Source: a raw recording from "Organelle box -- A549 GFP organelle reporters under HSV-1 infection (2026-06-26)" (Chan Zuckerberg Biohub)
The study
Live human lung adenocarcinoma cells (A549), each well carrying one GFP-tagged organelle marker, were left uninfected or infected with mCherry-tagged herpes simplex virus 1 at MOI 3 and imaged every 3 h on a spinning-disk confocal. The collection pairs organelle reporters with label-free phase, a DNA stain and a virus signal.

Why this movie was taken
It is one of 9 uninfected control fields (well A2) for the H2BC21 chromatin marker; 32 infected fields carry the same marker. It was not chosen for what it shows and may be uneventful. Top left: GFP-H2BC21, a maximum projection that may not span the cells' whole depth. Top right: phase reconstructed from brightfield, one plane. Bottom left: the virus's mCherry channel, one plane; no virus was added to this well. Bottom right: Hoechst (DNA), one plane. Seven frames, at 0, 3, 6, 9, 12, 15 and 18 h after virus was added to the infected wells; 0.352 µm per pixel. Cells can move, divide or detach unseen between frames. Fluorescence is reduced in size, with fixed contrast and gamma 0.7; the brightest parts can saturate. Bleaching, drift and focus are uncorrected.

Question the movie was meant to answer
Without virus, what do the cells, their nuclei and their chromatin look like over 18 h, and what, if anything, changes?

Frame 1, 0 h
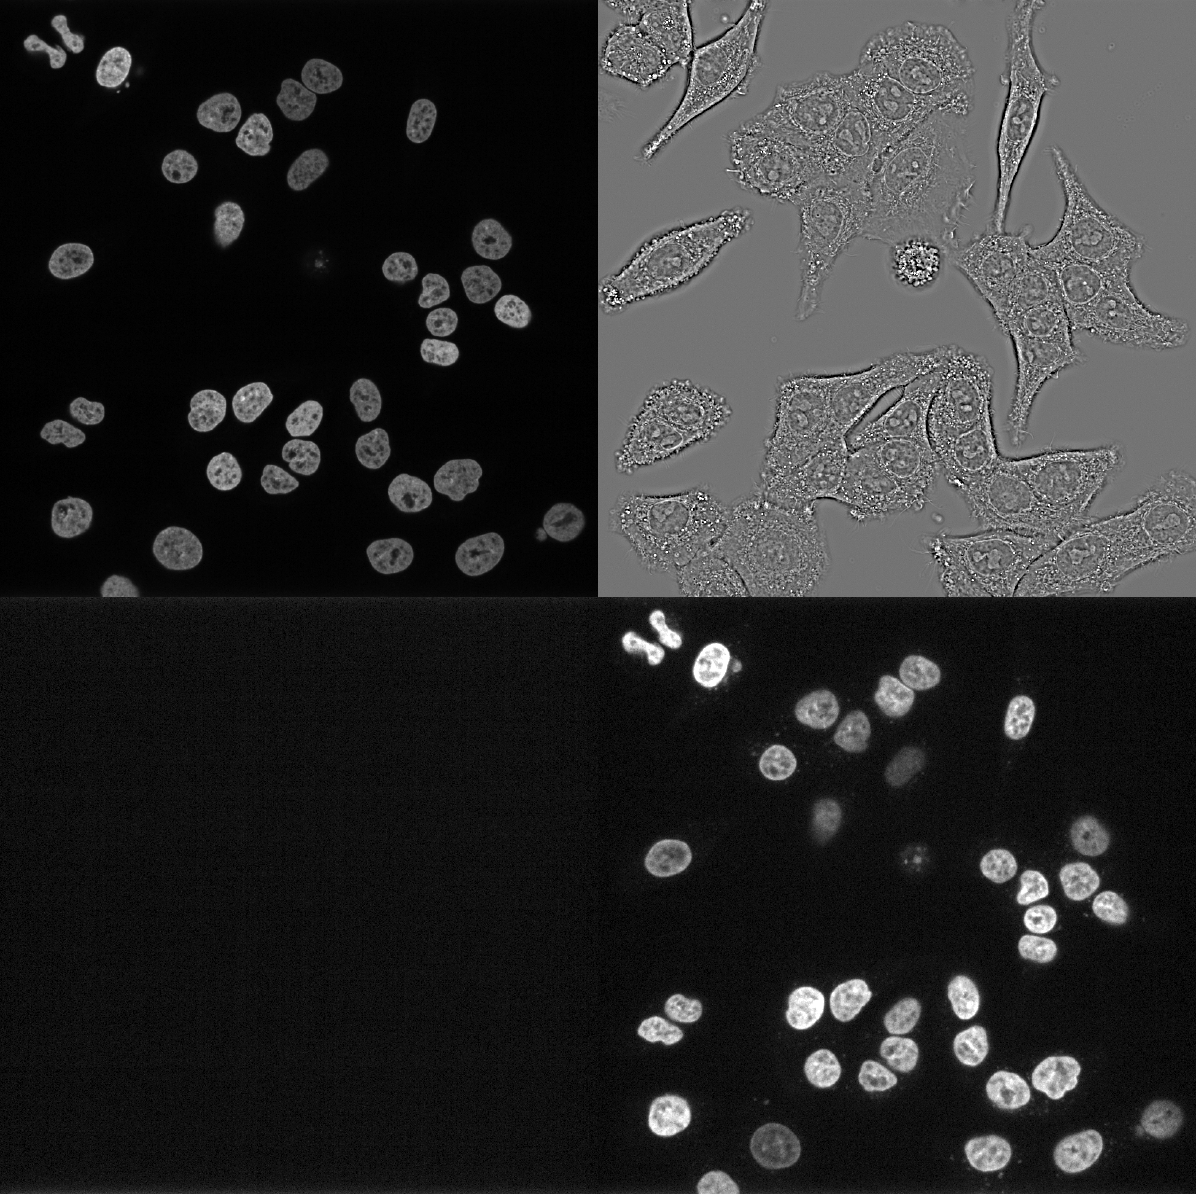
These are A549 cells, an epithelial-like lung cancer line that grows as adherent islands and keeps cycling while space remains. GFP-H2BC21 is a core histone built into nucleosomes, so it reports where chromatin lies and how tightly it is packed; Hoechst reports the DNA itself. In HSV-1 infection, known from other work, replication compartments expand and push host chromatin to the nuclear rim. This uninfected well supplies the baseline for that comparison, including normal division, migration and death.

At 0 h most cells are in interphase. They spread in loose islands with open substrate between them, and some are elongated or extend thin lamellae. Their oval nuclei carry mottled chromatin, with histone and DNA signals matching, and dark gaps where dense nucleoli appear in phase. Two neighbouring dumbbell-shaped, bright nuclei are probably recent sisters still reshaping after mitosis, though this frame cannot prove it. Small DNA bodies beside two nuclei may be micronuclei, a sign of earlier missegregation. One rounded, granular cell holds only faint, speckled histone and DNA signal, which suggests dying or fragmented chromatin, although a mitotic cell mostly above the imaged planes remains possible. The mCherry channel is empty, as expected without virus.

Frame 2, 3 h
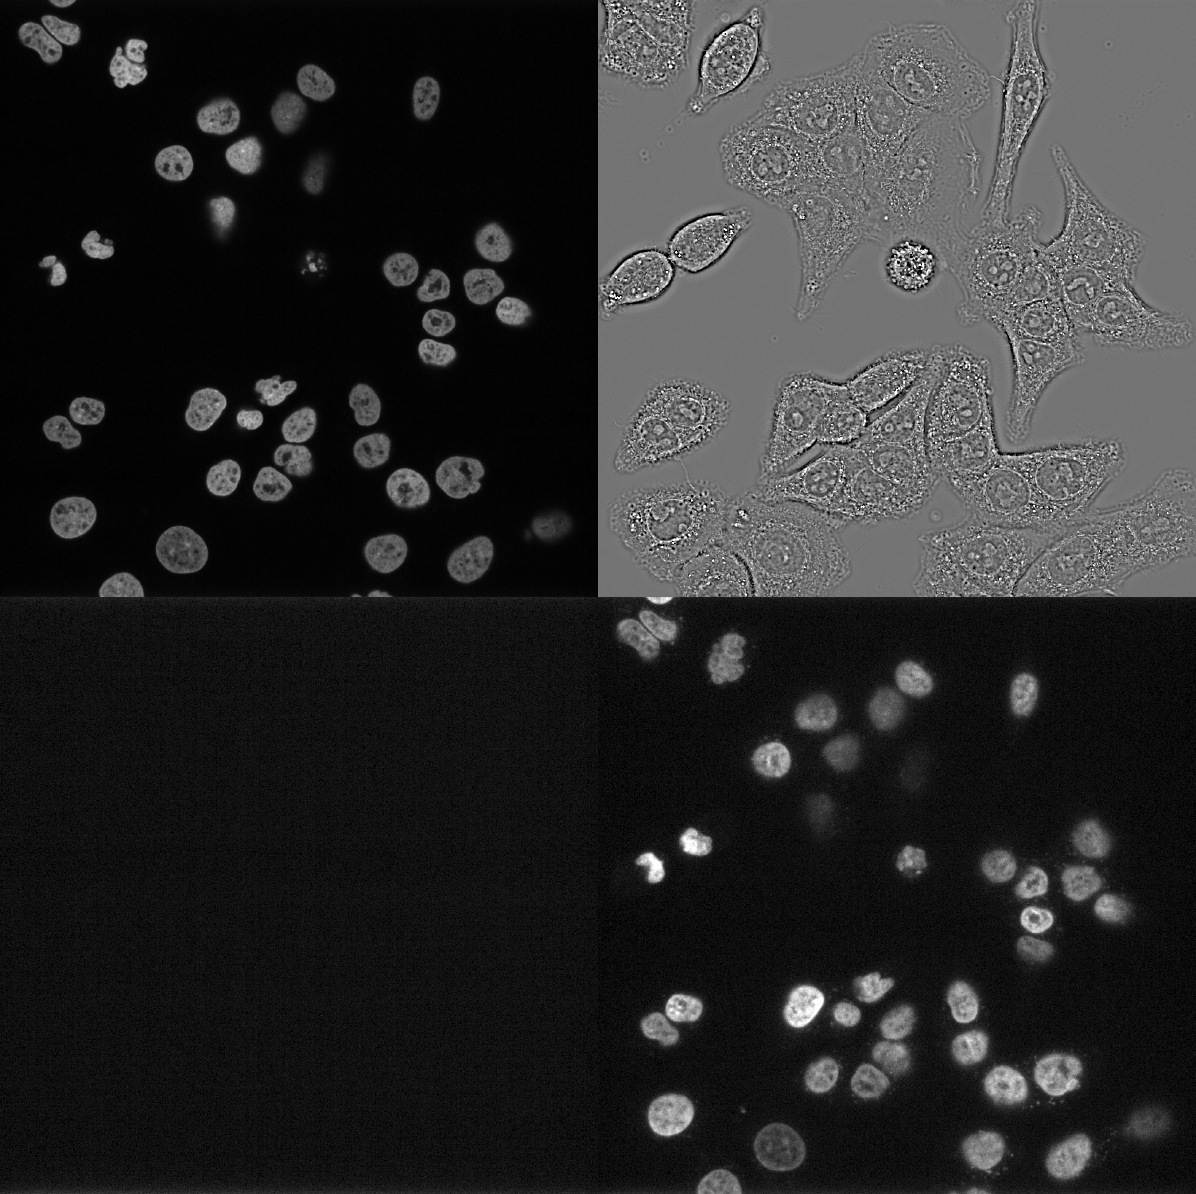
Cells are cycling: two divisions finished within these 3 h. The isolated elongated cell became two compact cells still touching end to end, and its smooth oval nucleus was replaced by two small, bright, indented ones, as expected when chromatin has yet to decondense fully in early G1. In the lower island, one nucleus gave way to a lobed nucleus and a smaller round one in two compact cells. Their inequality could reflect missegregation, or simply tilt and depth. The dumbbell pair has become broader and dimmer, supporting the recent-sister reading.

The nearby cell with the possible micronucleus has shortened, and its nucleus is now several lobes within what looks like one cell body. A faulty mitosis without cytokinesis is plausible; early death or overlapping sisters remain possible.

The round, granular cell is still round with clumped chromatin, more consistent with death than a normal, roughly hour-long mitosis, though mitotic arrest is possible. Several blurred, dimmer nuclei suggest a focus change rather than DNA loss. mCherry remains absent.

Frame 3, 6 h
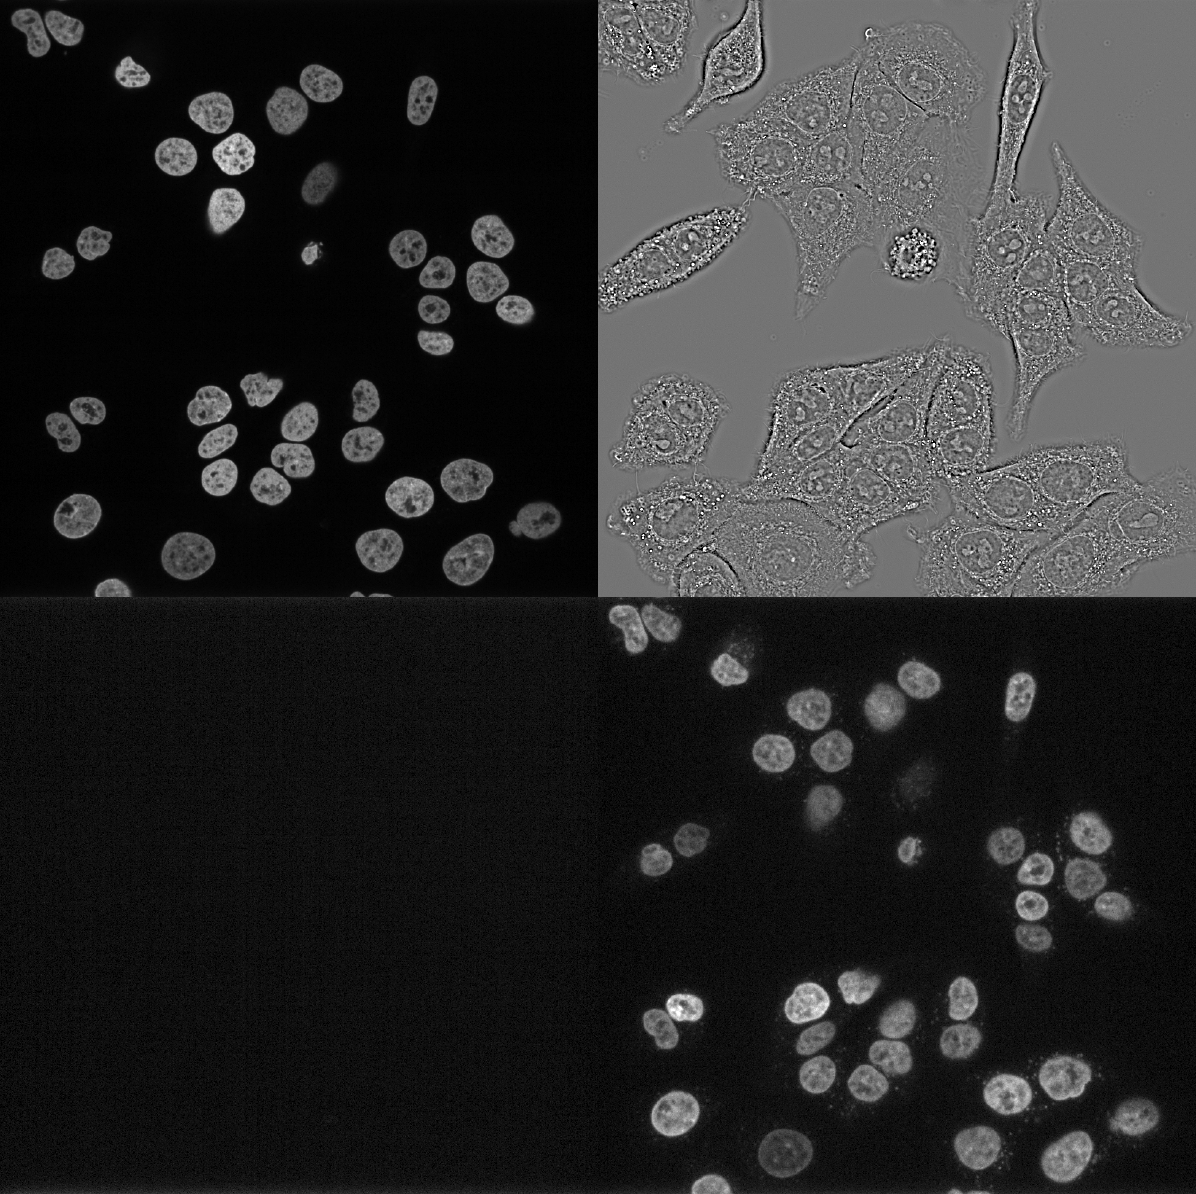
The newly divided cells are leaving mitosis and re-entering interphase; no new division is evident in this interval. In the isolated pair, the indented nuclei have become rounder and grown from roughly 80-100 to 120-130 µm², as expected when chromatin decondenses in early G1. Their DNA stain dropped far more than their histone signal, so unpacking alone does not explain the dimming; dye loss or the single Hoechst plane may add to it. The sisters have flattened into one outline, so close apposition or failed cytokinesis both remain possible. In the lower island, the smaller daughter nucleus has enlarged into a smooth oval.

Several older nuclei are also growing: three large ones in the lower part of the culture have gained about 20% in area since 0 h, probably as they pass through S phase or G2.

The cell with several nuclear lobes has respread with long tails, which weakens early death. Only one irregular nuclear body is sharp, but a faint haze of histone and DNA signal lies beside it, so more chromatin probably sits outside the imaged planes. The rounded cell now shows one small chromatin mass with fragments. It is no brighter than interphase nuclei, so death is favoured but settling into focus is possible. mCherry stays absent.

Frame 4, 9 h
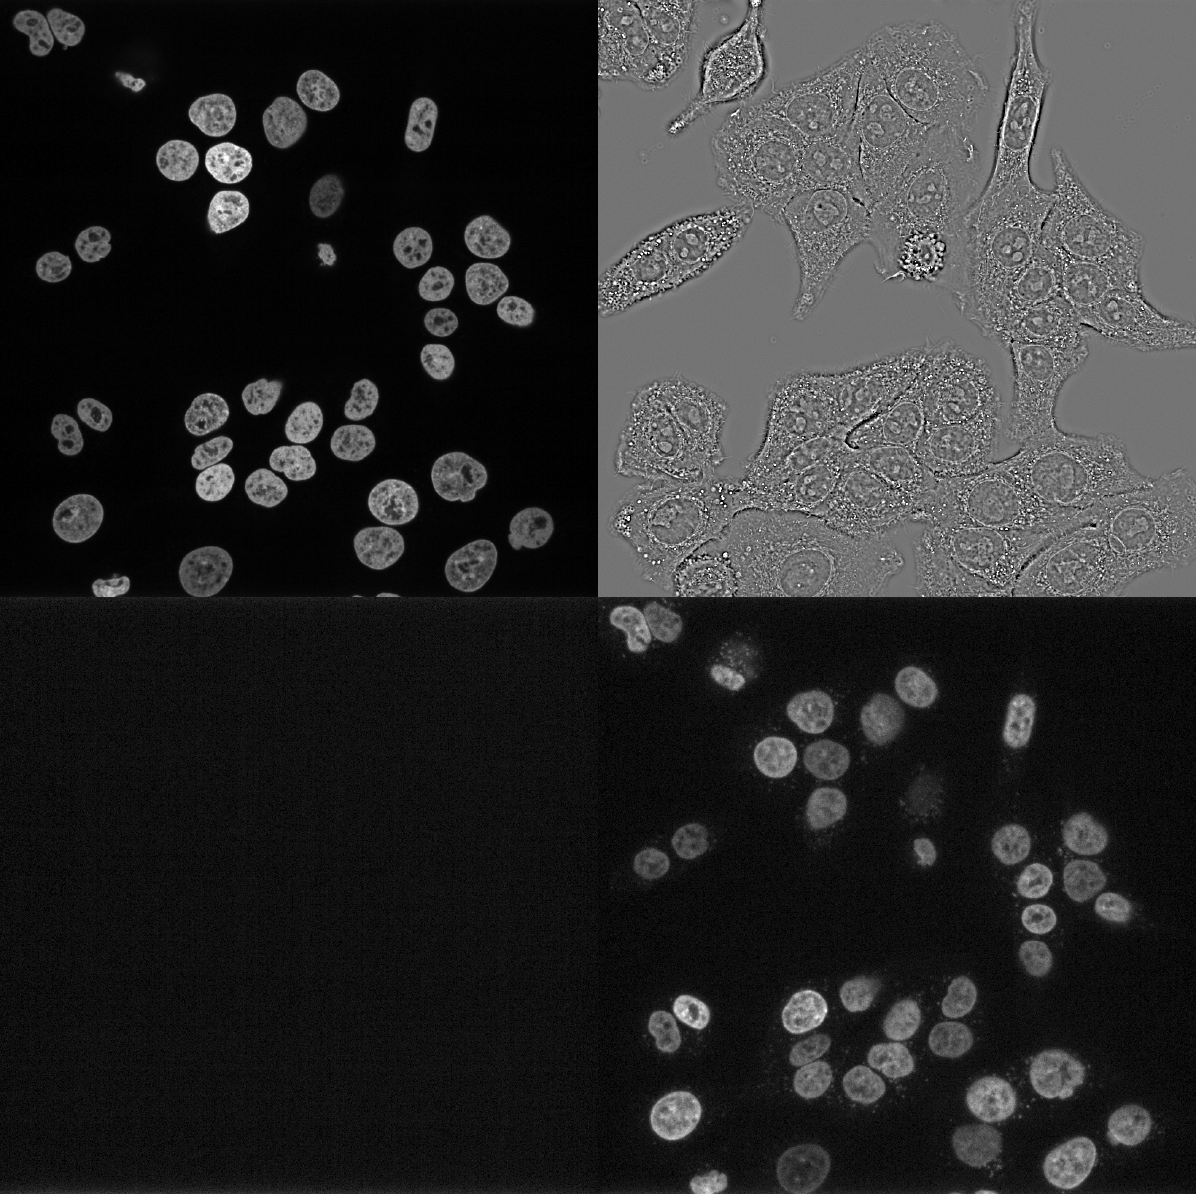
Most cells are in interphase, and the largest nuclei are still growing. In the lower-left cell the nucleus has reached about 270 µm², from 190 at 0 h, and two others in the lower island have expanded by about 40%. Growth of this size probably reflects DNA replication and preparation for division.

At the lower edge, a cell's smooth nucleus has given way to a brighter, deeply indented one, and the cell body has become coarsely granular. That resembles a daughter fresh from mitosis whose sister lies beyond the field; early injury or nuclear distortion remains possible because the edge cuts the nucleus. No complete division is visible elsewhere.

The tailed cell shows only a small sharp nuclear body, but its cell body is thick and sharply outlined and a haze of both histone and DNA signal lies beside that body. Its nuclear material has probably risen out of the imaged planes, so the apparent shrinkage is not good evidence of chromatin collapse. The rounded cell still holds one compact chromatin mass without resolving into daughters, further favouring death over mitosis.

The tapered cell below the right-hand island has broadened its lower end against the lower island, joining the two groups, probably through lamellar spreading. mCherry remains absent.

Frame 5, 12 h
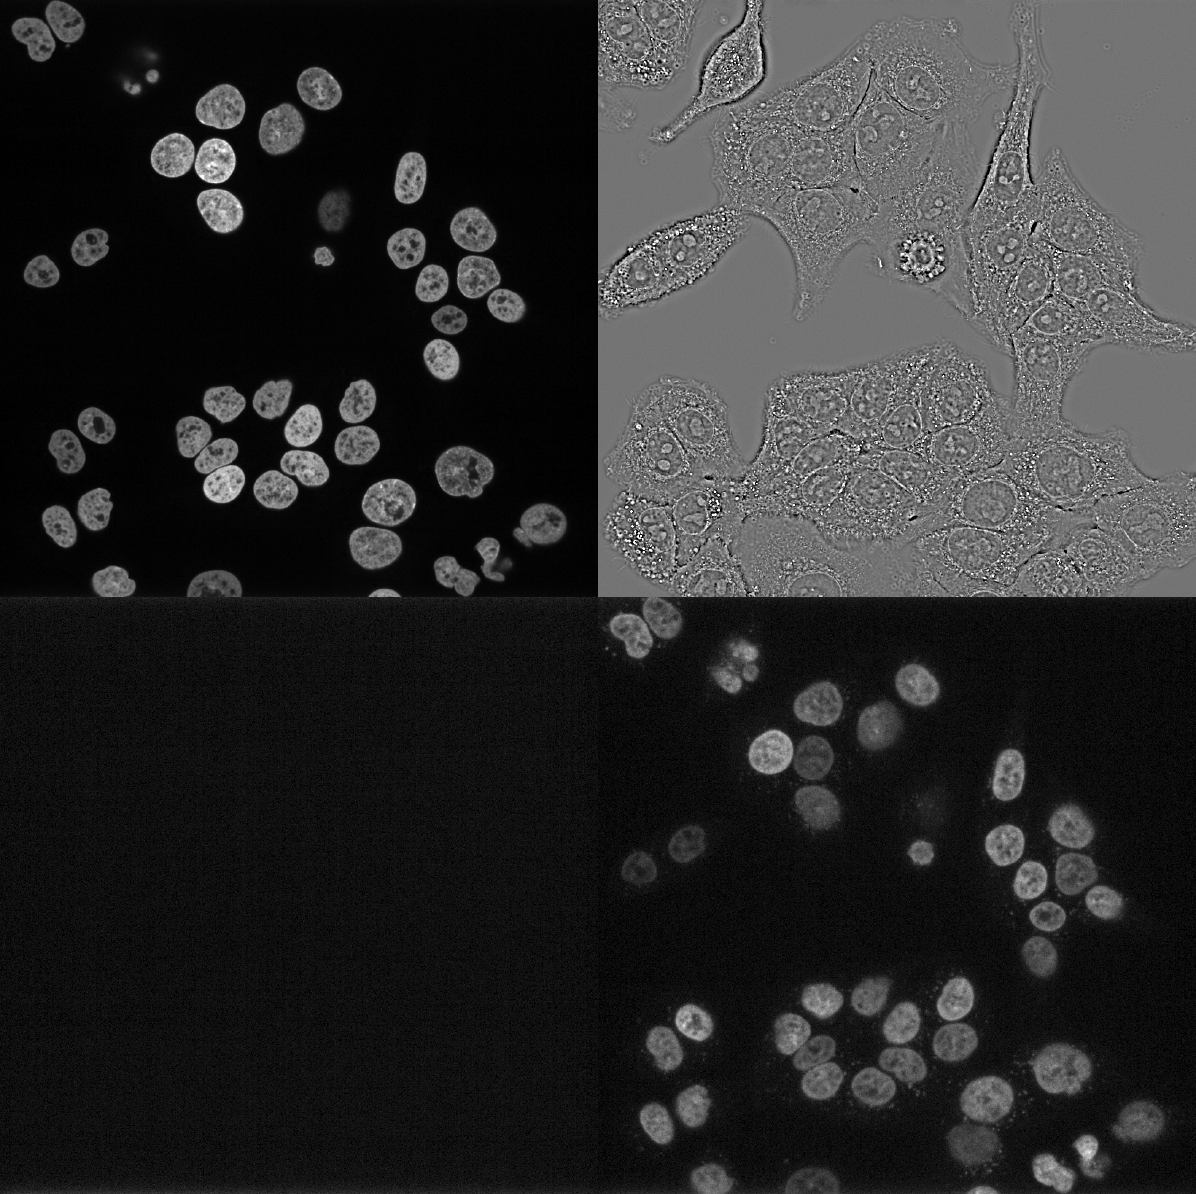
The population has re-entered division: three cells completed mitosis in this interval. Two gave fairly matched daughters. At the lower left, the nucleus that had grown to about 270 µm² was replaced by two smaller ones in neighbouring granular cells, and at the left edge of the lower island another became two. Their mottled chromatin shows they are already back in interphase. The third, near the lower right, left a two-lobed nucleus and a bent, tapered one with a dim body beside it. That irregularity may reflect lagging or missegregated chromosomes, although newly re-forming nuclei can also be lobed.

The tailed cell contains two larger DNA bodies with a small round one between them, while the histone projection captures only parts of the larger two. It is therefore probably a thick cell with two nuclei and a micronucleus lying partly outside the projected depth, as after a faulty mitosis; death by fragmentation is less likely because the cell stays attached and spread. The rounded cell keeps its compact chromatin without dividing.

The lower-edge nucleus is now larger, dimmer and mottled, though still lobed, as expected of a daughter entering G1. The elongated cell above the right-hand island has moved its nucleus about 19 µm toward that island. mCherry remains absent.

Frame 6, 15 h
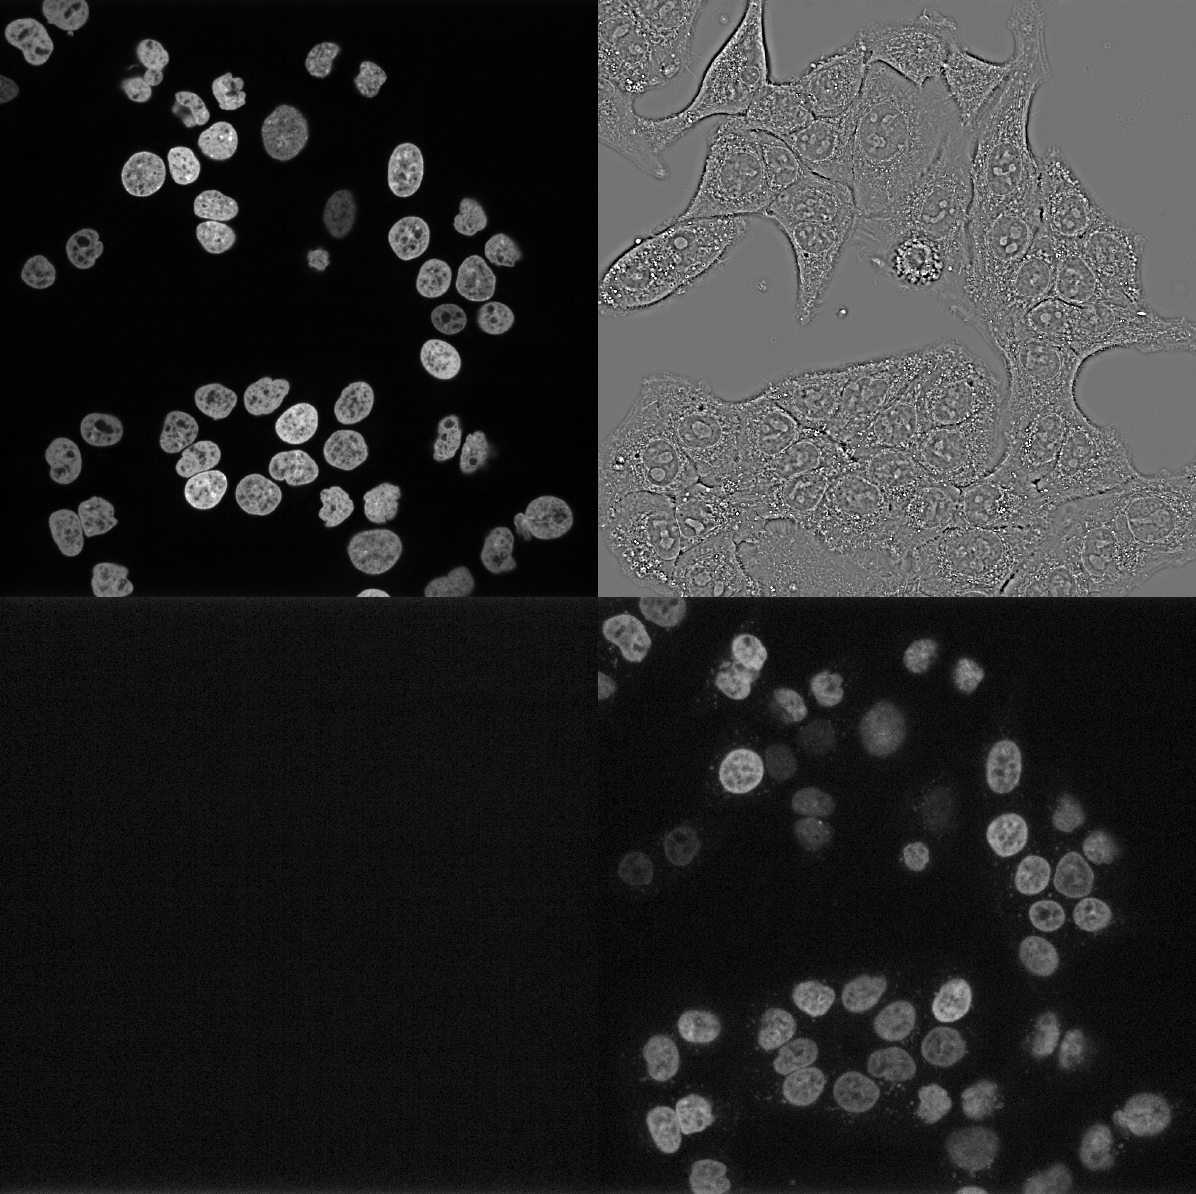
Division has accelerated: seven nuclei were replaced by pairs of smaller ones, against three in the previous interval. Four of these cells were in the upper island, one at the upper edge of the right-hand island, and two in the lower island, including the two nuclei that had swollen to roughly 290 and 320 µm². Some daughters remain notched and compact, while others are smooth ovals, so they probably sit at different points in early G1. One upper pair shares its mother's faint Hoechst signal, supporting that lineage. The upper island has filled with smaller cells and spread to contact the tailed cell.

The tailed cell has flattened and spread broadly, and its chromatin is now sharp: two oval nuclei joined by a small round body, with histone and DNA signals matching. This argues against death; the cell probably survives as a binucleate cell with a micronucleus, although two tightly apposed sisters cannot be excluded. The irregular lower-right nuclei have also filled out and the dim body is no longer distinct, weakening missegregation in favour of post-mitotic reshaping.

The rounded cell stays compact and undivided. mCherry remains absent.

